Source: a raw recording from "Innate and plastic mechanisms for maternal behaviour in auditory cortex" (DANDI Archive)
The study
Mouse pups away from the nest emit ultrasonic distress calls, and virgin females can learn to retrieve them while co-housed with a mother and litter. The authors imaged calcium in excitatory or inhibitory neurons of the auditory cortex of female mice while playing pure tones, pup calls, or calls morphed to be faster or slower, asking how much sensitivity to calls is innate and how experience and oxytocin shape it.

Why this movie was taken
It is one of many recordings following co-housed virgins, tested for retrieval every 12 hours. Mouse NV50 (C57BL/6) is still classed as naive, 24 h before her first retrieval. Pup calls with changed intervals between syllables were played; sound times are not stored. One grey panel shows in vivo two-photon imaging of a calcium indicator (type not recorded) in excitatory neurons; a cell brightens as calcium rises with firing. The clip is 232 frames over 59.14 s (about 3.9 frames per second), an excerpt from raw frames 737-970 of 2020. It has a 3-frame (0.8 s) running mean, slight smoothing, fixed contrast and 1.5-fold enlargement; brief events are blurred. Motion and bleaching are uncorrected. Scale is not recorded; the picture may be rotated or mirrored. The excerpt was not chosen for its content and may be uneventful.

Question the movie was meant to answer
Which excitatory neurons, if any, change in calcium during playback of tempo-morphed calls at this stage, and when?

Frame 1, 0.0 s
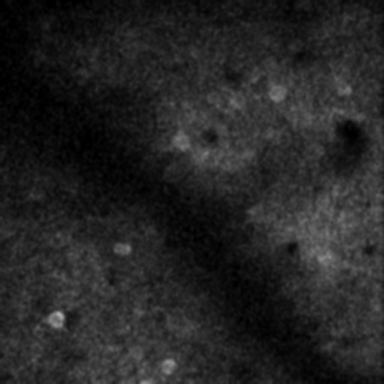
Excitatory neurons of the auditory cortex sit here in a mesh of dendrites and axons, and most of them are quiet, so only a handful of cell bodies stand out from the diffuse glow of the neuropil. Several of these, such as the brightest one across the dark band from the close-up region, look like rings, as expected when the indicator fills the cytoplasm but is kept out of the nucleus. The rounder, evenly filled soma in the close-up may be cut above or below its nucleus, or may have indicator inside it. A single frame cannot tell high resting calcium from strong expression.

The broad dark band is probably the shadow of a surface vessel, and the smaller dark holes are probably vessels running through the plane, since blood carries no indicator.

When such a neuron fires, calcium enters through voltage-gated channels and the indicator brightens, then fades over about a second or longer as calcium is pumped out. Calls with altered syllable intervals test whether these cells are tuned to the natural tempo. In other work, pairing calls with oxytocin or maternal experience reshapes such responses. This virgin does not yet retrieve, so any responses would reflect innate tuning plus whatever co-housing has already added.

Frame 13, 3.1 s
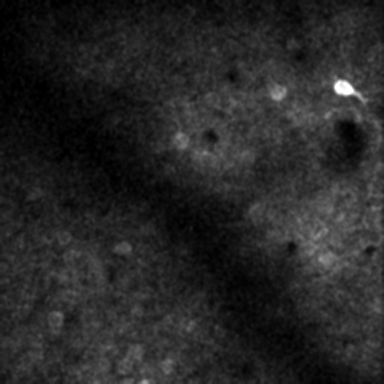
Two excitatory neurons on the same side of the dark band fire one after the other, not together. The rounder soma brightens between 1.0 and 1.5 s, stays bright at 2.0 s and is almost back to its starting level by 3.1 s, a fast rise and slower fall that fits a short burst of spikes followed by calcium clearance. Its neighbour beside the large dark hole stays a faint ring until 2.6 s, then flares by 3.1 s, probably from a stronger burst. Calcium also lights up a process leaving this soma, probably a proximal dendrite invaded by back-propagating spikes. Surrounding cells and neuropil barely change, so a focus shift is unlikely.

The bright ring-shaped neuron across the band dims by 0.5 s and stays dim, so its initial brightness was probably the tail of an earlier transient, not strong expression.

Without sound times, these events could be call responses or spontaneous firing.

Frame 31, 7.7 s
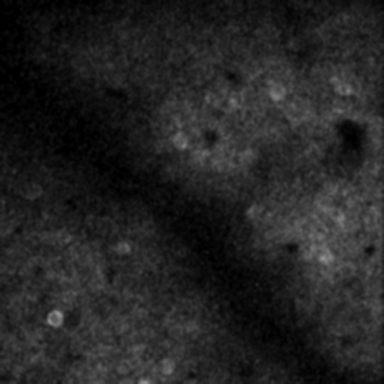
The strongly active neuron beside the large dark hole clears its calcium over roughly 3 s. It is still very bright at 3.8 s, clearly dimmer by 4.6 s and back to a faint, dark-centred soma by about 7 s. Its process fades from view sooner, probably because a thin dendrite has more membrane per volume to pump calcium out, though its weaker signal would also sink into the neuropil first. The slow tail fits a strong burst with no comparable second one.

Activity then appears in other single cells. The rounder soma fires again, more weakly, peaking near 6.1 s. Across the band, an oval soma brightens modestly from 5.4 to 6.9 s, and a ring-shaped neuron rises sharply only at 7.7 s. It is probably the ring that was bright at the start, which supports the idea of an earlier transient.

This staggered, sparse firing shows no shared population response. Different call preferences or spontaneous spiking could both explain it.

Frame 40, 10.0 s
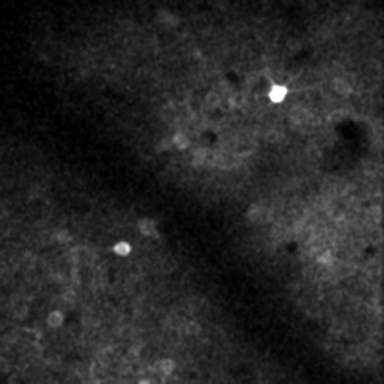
Firing is now closer to synchronous, with two distant excitatory neurons loading with calcium within about half a second. The ring-shaped neuron goes first, peaking around 8.2 to 8.4 s and down by more than half by 9.2 s. The rounder soma, which fired at 1.5 s and weakly at 6.1 s, then starts to rise at 9.2 s and is saturated by 9.7 s, with several thin dendrites lit around it. This third event is its strongest so far, probably a burst with spikes spreading back into the dendrites. Across the band, the oval soma follows by about half a second, flaring from 9.5 to 10.0 s, much more than earlier. Shared drive, such as a call, or a spontaneous network event could explain the pairing, as could chance.

A paler soma at the band edge rises with the oval soma and is still gaining at 10.0 s, and other faint outlines appear. The tissue slips sideways by less than a tenth of a soma width near 9.0 s, just before the flares, so a focus change could add to these weak signals, though hardly to the two large ones. The animal may also have moved, and movement itself could drive firing.

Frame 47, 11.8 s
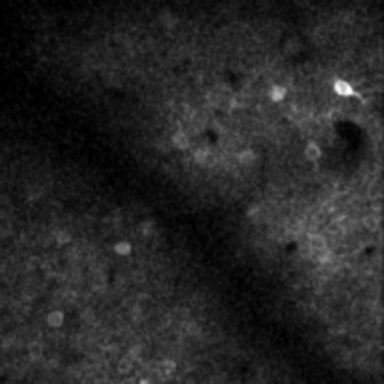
The rounder soma and the oval soma that flared together now clear their calcium together, with no sign of a second strong burst, while an earlier active neuron fires again near the large dark hole. The rounder soma drops below saturation over the next second and is only modestly bright by 11.8 s. Its thin dendrites fade first, by about 10.5 s. The oval soma across the band falls over a similar time.

The process-bearing neuron near the hole, the same cell that burst at 3.1 s, is a faint soma until 11.3 s. It becomes a ring with a process at 11.5 s and is very bright by 11.8 s, as calcium probably builds during a burst that again reaches its proximal dendrite. Firing thus returns to it about 2 s after the pair, whether sound-driven or spontaneous.

A dimmer ring right beside the hole appears in the same half second, with short processes at both ends, and is several times brighter by 11.8 s than at 11.3 s. The surrounding neuropil keeps its texture, so this is more likely a weaker burst in a second neuron than a focus shift, which could still explain the faintest outlines elsewhere.

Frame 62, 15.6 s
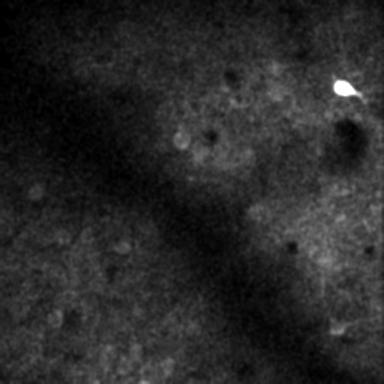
The process-bearing neuron near the large dark hole keeps its calcium high while its neighbours fall quiet. Its soma begins to saturate at about 12.0 s, is almost wholly saturated by 13.1 s and still is at 15.6 s, with its proximal process lit, whereas its own burst at 3.1 s cleared over about 3 s. It has therefore probably kept spiking or fired several bursts. A dip centred near 15.1 s followed by recovery fits a pause and renewed firing, but saturation hides finer changes.

The pair that flared near 9.7 s finish clearing: the oval soma is faint by about 13.8 s and the rounder soma nearly merges with the neuropil by 15.6 s. The ring beside the hole peaks at 12.3 s, with its processes, and is mostly cleared about a second later, a rise and fall that fit one short, weak burst.

At 15.6 s a small soma-like patch with a process appears at the far edge of the dark band. The diffuse glow rises by about a tenth over much of the field at the same time, even inside the vessel shadow, so the patch could be an optical or focus change rather than a new transient. Sustained firing in one cell shows no population-wide response, and without sound times it cannot be tied to a call.

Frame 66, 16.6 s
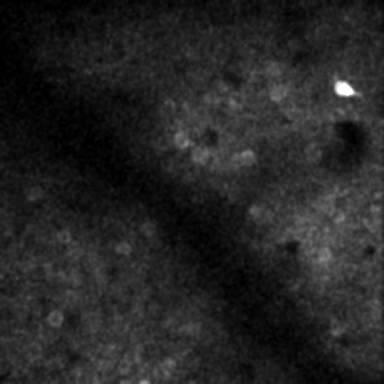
The process-bearing neuron may be starting to clear its calcium after several seconds of sustained firing. Its soma is still mostly saturated, but the saturated area shrinks and its proximal process shortens and dims from 16.4 s, the order seen when the earlier bursts ended. A small focus shift could contribute, because by 16.6 s the large hole changes shape, and a pale ring across the band looks more complete without clearly brightening.

The soma-like patch at the band edge holds through 16.1 s, then nearly vanishes by 16.6 s, along with a thin process running toward it. This is much faster than the roughly 3 s clearance after the strong bursts, and the diffuse glow that rose with it falls back over the same half second. It was therefore more likely a structure crossing the focal plane than a transient.

Between the large hole and the band, another soma brightens modestly from 15.9 to 16.4 s and then eases. It peaks after the diffuse glow has mostly fallen, which favours weak firing, though the shift makes this uncertain. No new strong burst appears.

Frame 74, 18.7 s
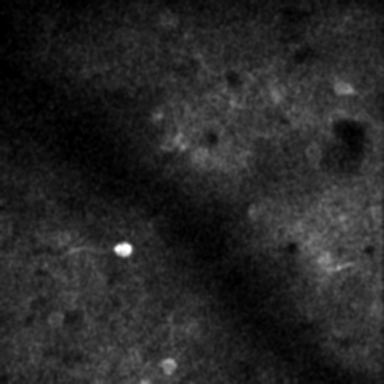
Calcium clears from the process-bearing neuron just as a group of excitatory neurons across the band begins to fire. The process-bearing neuron leaves saturation after 16.9 s and is only modestly bright by 18.7 s, its process almost gone. This confirms that its long firing has ended or slowed sharply.

Across the band, the oval soma that flared near 9.7 s fires again. It brightens slightly by 17.4 s, holds, then jumps between 17.9 and 18.4 s and saturates by 18.7 s, as if a few spikes came before a strong burst. A thin process pointing away from the band lights up with it, probably a dendrite invaded by spikes. Its earlier companion, the rounder soma, stays at its resting level.

By 18.4 s a distant soma on the oval soma's side also rises, in the cell body that was moderately bright in the first second, and a dendrite-like process brightens on the large-hole side. Shared drive, such as a call, could explain this near-coincidence. The tissue slips sideways by about a tenth of a soma width near 17.9 s and faint rings fade, so a focus shift may add to the weaker signals, though hardly to the oval soma's flare. Movement or arousal could also be the shared drive.

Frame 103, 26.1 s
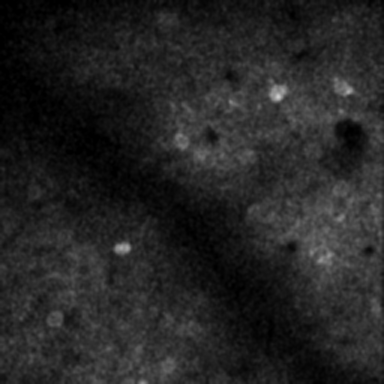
The oval soma across the band clears only partly before firing again, and then bursts with the rounder soma. It is saturated at 18.7 s and dimmer by 20.0 s, rebounds modestly at 22.0 s before its calcium has returned to rest, sags to 23.6 s, then is near saturation at 24.8 s and still about half bright at 26.1 s. On the large-hole side, the rounder soma, its partner in the 9.7 s flare, stays faint until 23.6 s, peaks at 25.1 s with thin dendrites lit around it, and is declining by 26.1 s. The oval soma leads by about half a second, whereas it followed at 9.7 s. This reversal argues against one cell simply driving the other. Shared input, a call or a network event remains possible, but two instances are too few to decide.

The process-bearing neuron, after fading, brightens modestly from 25.3 s and peaks near 25.9 s, probably from renewed firing. A small soma on the large-hole side has its own brief transient at 23.0 to 24.3 s. The distant soma active across the band at 18.7 s fades by about 23 s.

The ring beside the small central hole becomes more complete without clearly flaring, so a slight focus shift may explain it.

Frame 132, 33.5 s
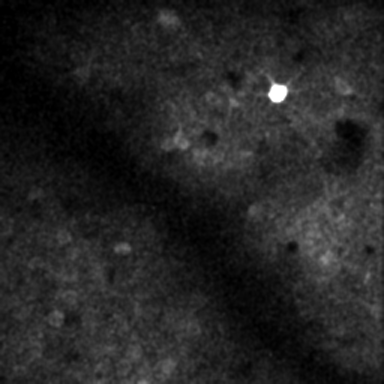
Two excitatory neurons on the large-hole side now take turns bursting, and the apparent pairing of the rounder soma with the oval soma across the band weakens. The process-bearing neuron dims by 27.4 s, then is partly saturated at 28.7 s with its process lit, so a fresh burst probably reached the proximal dendrite. It falls by about half by 30.5 s, rises slightly again at 31.2 s and is faint by 33.5 s. A few later spikes probably prolonged the decline.

The rounder soma clears its earlier calcium into the neuropil by 31.0 s. It rises from 32.0 s and is saturated from 32.5 s onward. Several dendrites radiate from it at 32.8 to 33.0 s and are already shortening by 33.5 s while the soma stays saturated, as if an opening burst drove spikes through the dendritic tree and firing then continued at a lower rate. The oval soma instead brightens modestly at 31.0 s and is fading as the rounder soma flares. Shared input therefore does not reliably recruit both cells strongly, although a weaker, staggered link remains possible.

A small soma on the large-hole side fires near 28.2 s and fades over about 2 s, like other weak transients; another faint one near 31.0 s could be weak firing or a focus shift.

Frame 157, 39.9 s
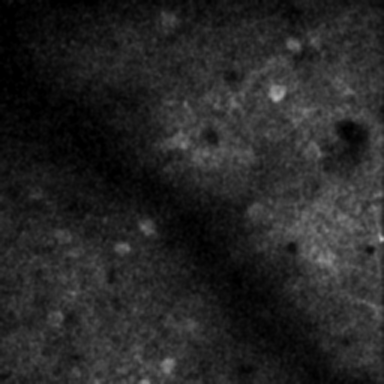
The rounder soma ends its long burst and clears calcium, while other excitatory neurons fire in small groups. Its soma stays largely saturated to 35.8 s, but its dendrites have already faded. It drops sharply by 36.9 s, then rebounds by almost half at 37.6 s before declining to a modest ring at 39.9 s. The rebound is probably a second, shorter burst on leftover calcium.

A nearby soma brightens from 34.6 s, peaks near 35.8 s and then lingers dimly. Across the band, the oval soma and the distant soma rise together between 35.6 and 35.8 s and peak near 36.1 and 36.4 s, repeating their joint firing near 18.7 s. The oval soma rises again at 37.4 s. Their repeated shared onset is better evidence of common input than the oval soma's pairing with the rounder soma, which was already saturated when they began. The band-edge soma then appears by 37.9 s, holds its calcium for about a second and declines slowly. A call, arousal or a spontaneous network event could each recruit such subsets.

At 39.9 s a bright process appears at the field's margin, possibly belonging to an active cell outside it; a focus shift remains possible, as it does for the faint ring near the large hole.

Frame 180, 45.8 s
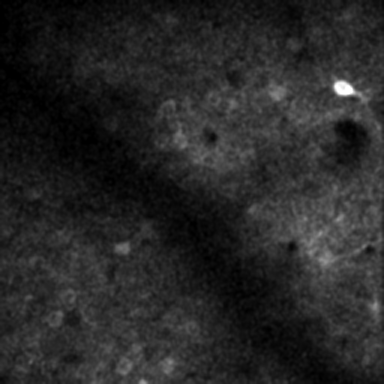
Firing jumps between small sets of excitatory neurons again, first across the dark band and then near the large hole. The oval soma is dim at 42.0 s and near saturation by 43.0 s. The distant soma on the same side brightens in the same second, more weakly, as it did near 18.7 and 36 s. The oval soma is declining by 43.8 s, while the distant soma holds to about 44.0 s; both are low by 45.8 s, as expected of short bursts followed by calcium clearance. This third joint onset makes common input to the two, such as a call or a change of state, more likely than chance. The rounder soma does not flare, so its pairing with the oval soma looks still less reliable.

Near the large hole, the process-bearing neuron is a faint outline at 44.8 s and partly saturated by 45.8 s. Its curving process is lit too, probably a proximal dendrite loaded by back-propagating spikes.

Several faint rings and a thin process elsewhere also become clearer at 45.8 s, probably from a small focus shift rather than wider recruitment. The process at the field's margin is nearly gone by 42.0 s.

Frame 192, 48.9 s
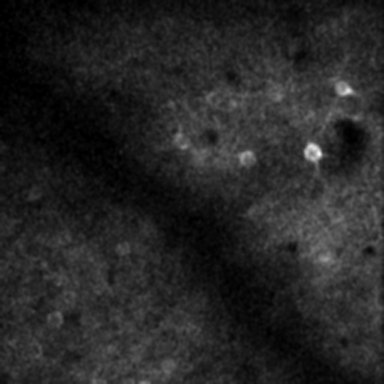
Two excitatory neurons on the large-hole side load with calcium together as the process-bearing neuron's burst ends. One, right beside the hole, is a faint ring at 48.4 s and a bright, dark-centred soma with a short process by 48.9 s, so spikes have probably spread into a proximal dendrite. It is the ring that fired weakly near 12.3 s. The other, farther from the hole, is the soma that brightened modestly near 16.4 s, and it rises more weakly in the same half second. Near-synchrony fits shared input, such as a call, but the running mean blurs their order, and chance remains possible. A focus shift might sharpen them, but hardly explains the flare beside the hole while the surrounding neuropil stays steady.

The process-bearing neuron stays partly saturated to 46.9 s, then clears steadily and is moderately bright by 48.9 s, with its process lost sooner, as after earlier bursts. A small soma nearby brightens only around 46.9 s, from weak firing or a focus shift. Across the band, the oval soma keeps fading.

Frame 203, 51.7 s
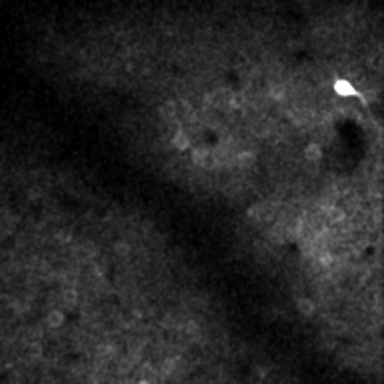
The process-bearing neuron starts firing again before its last burst has fully cleared, while the pair that fired together falls silent. Its soma begins to rise at about 48.9 s, within roughly half a second of the pair, much as it fired with the ring beside the hole near 11.5 to 12.3 s. It is mostly saturated by 49.7 s, dips by 51.2 s, then saturates again at 51.7 s. Its curving process is then lit farther along, probably a proximal dendrite loaded by back-propagating spikes. The two rises, roughly 2 s apart, suggest separate bursts on top of leftover calcium. Repeated calls could drive them, as could intrinsic or spontaneous bursting.

In the pair, the weaker soma is already fading at 49.4 s, whereas the ring beside the hole stays very bright until then and is a faint ring by about 50.7 s, its process lost first. If the three cells shared an input, it therefore drove them unequally. The quick clearance in the pair fits short bursts.

A faint ring near the band appears at 51.7 s, from weak firing or a focus shift.

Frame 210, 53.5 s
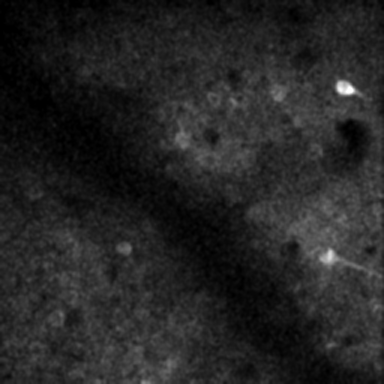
The process-bearing neuron begins to clear its calcium as firing moves to a neuron farther from the large hole, on the same side of the band. The process-bearing soma stays saturated to about 53.0 s, and its interior drops below saturation by 53.5 s. Its process has shortened well before that, the same order as after earlier bursts.

The newly active soma is a pale patch until 52.2 s, then brightens from 52.7 s with a long, straight process, probably a dendrite loaded by back-propagating spikes. The tissue makes its largest sideways slip of the clip so far near 52.7 s, a little over a tenth of a soma width, and faint rings beside the hole and near the band fade by 52.7 to 53.0 s. A small focus shift may therefore help bring the process into view, or movement of the animal may accompany the firing. The soma keeps brightening afterwards, which favours real firing.

Across the band, the oval soma rises only at 53.3 to 53.5 s. This lag of roughly half a second could reflect staggered responses to one input or unrelated firing. The rounder soma brightens weakly, perhaps from the focus shift.

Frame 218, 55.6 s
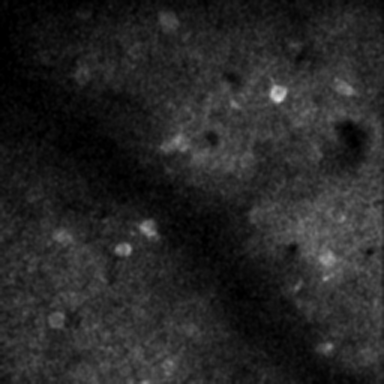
Several excitatory neurons across the dark band now load with calcium within about half a second, the broadest recruitment so far. The oval soma stays moderately bright without a strong burst. A soma farther from the band rises by 54.3 to 54.5 s and is fading after 54.8 s. The band-edge soma emerges at 54.5 s and stays bright to 55.6 s. This cluster fits a shared input, such as a call, or a spontaneous network event. The tissue slips sideways repeatedly between 52.7 and 55.3 s, so a small focus shift could add to the weaker signals and movement or arousal could be the shared drive, but the cells' different time courses favour some real firing.

On the large-hole side, the process-bearing neuron clears to a faint soma by 55.6 s. The neuron with the long process follows, its process fading before its soma, probably a dendrite clearing first.

The rounder soma, weak since 53.5 s, then flares between 55.3 and 55.6 s as a bright ring with a short process. This probably marks the start of a burst, about a second after the cluster.

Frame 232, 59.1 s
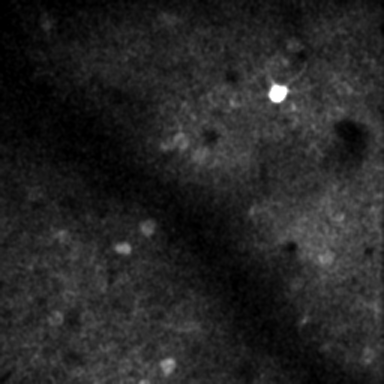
The rounder soma turns its opening burst into sustained firing while a second group across the band fires more briefly. It brightens by 56.1 s, eases slightly at 56.6 s, then climbs to near-complete saturation by 58.6 s. By 59.1 s thin dendrites radiate from it, probably because renewed spiking has spread calcium into them, as in its bursts near 9.7 and 32.8 s. It keeps its place among its neighbours throughout, so it is the same cell that flared with the oval soma earlier.

Across the band, the distant soma is barely visible at 55.6 s and very bright at 56.1 s, just as the oval soma brightens again, their fourth joint onset. The oval soma is declining from 56.8 s, while the distant soma stays bright to about 57.6 s, so its firing probably lasts longer. This near-coincidence fits shared input, although the rounder soma keeps firing long after. The process-bearing neuron sinks into the neuropil by about 57.9 s.

A small ring and process beside the saturated soma appear at 57.3 s and fade by 59.1 s, from weak firing or a focus shift. Sparse, unequal recruitment persists to the end; without sound times, call responses remain unproven.

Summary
Excitatory neurons load calcium when they spike and clear it afterwards, so the indicator shows which cells are active within a fairly steady neuropil. Firing was sparse and unequal, and a few cells did most of it. The rounder soma on the large-hole side fired near 1.5 and 6.1 s, burst at 9.7 and 25.1 s, stayed saturated from 32.5 to about 36 s, rebounded at 37.6 s and was saturated again at 59.1 s. The process-bearing neuron near the large hole burst at 3.1 s, stayed high from 11.5 to about 17 s, and burst again near 28.7, 45.8, 49.7 and 51.7 s. A separate ring right beside the hole fired at 12.3 s and more strongly at 49 s, both times within about a second of the process-bearing neuron. Across the vessel shadow, the oval soma peaked near 10.2, 18.9, 24.8, 36.1, 43.0 and 56.3 s. A distant soma joined it at 18.7, 36, 43 and 56 s. The widest recruitment came from 53.5 to 56.1 s. Short bursts fell by half in about a second and were mostly clear in about 2 to 3 s; processes generally faded before somata.

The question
Partly. The movie shows which neurons change calcium and when, but not whether altered-tempo calls caused it. The clearest are the rounder soma, the process-bearing neuron, the oval soma, the distant soma and, at 49 s, the ring beside the hole. Each brightens and fades at a fixed position, so these are not fixed labelling. Weak rings and processes remain uncertain because the tissue slips sideways slightly, by up to about a tenth of a soma width, and focus may shift with it. No response involves the whole population. Without sound times, tempo preference, innate tuning and effects of co-housing cannot be judged, and spontaneous firing remains possible.

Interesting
First, the rounder soma and the process-bearing neuron hold saturated calcium for seconds, while other cells fire briefly. The rounder soma does so again in a companion recording of the same field at the same stage. This could mean stronger excitability, longer-lasting input, or an indicator that saturates easily. I am confident of the difference in duration, not its cause. Cell-attached recording during imaging would test it.

Second, some cells start together. The oval and distant somata share four onsets here, more than time-shifted traces predict, but do not covary in the companion recording. The oval and rounder somata flare together at 9.7 and 24.8 s in opposite order, and their correlation is no more than borderline. Shared input that depends on stimulus or state is possible. Confidence is low. Correlations across all 2020 frames, and in silence, would help.

Third, the rounder, oval and distant somata tend to start firing within about a second of small sideways slips of the tissue, whereas the process-bearing neuron and the ring beside the hole start while the tissue is still. The pattern was noticed afterwards and is not clear in the companion recording, so confidence is low. Focus change could contribute, but so could movement of the animal: in other work, ongoing activity of 52% of auditory cortical neurons rose with running speed and that of 24% fell (PMC10499203). Aligning the traces to running, pupil and recovered sound times would separate movement from call responses.

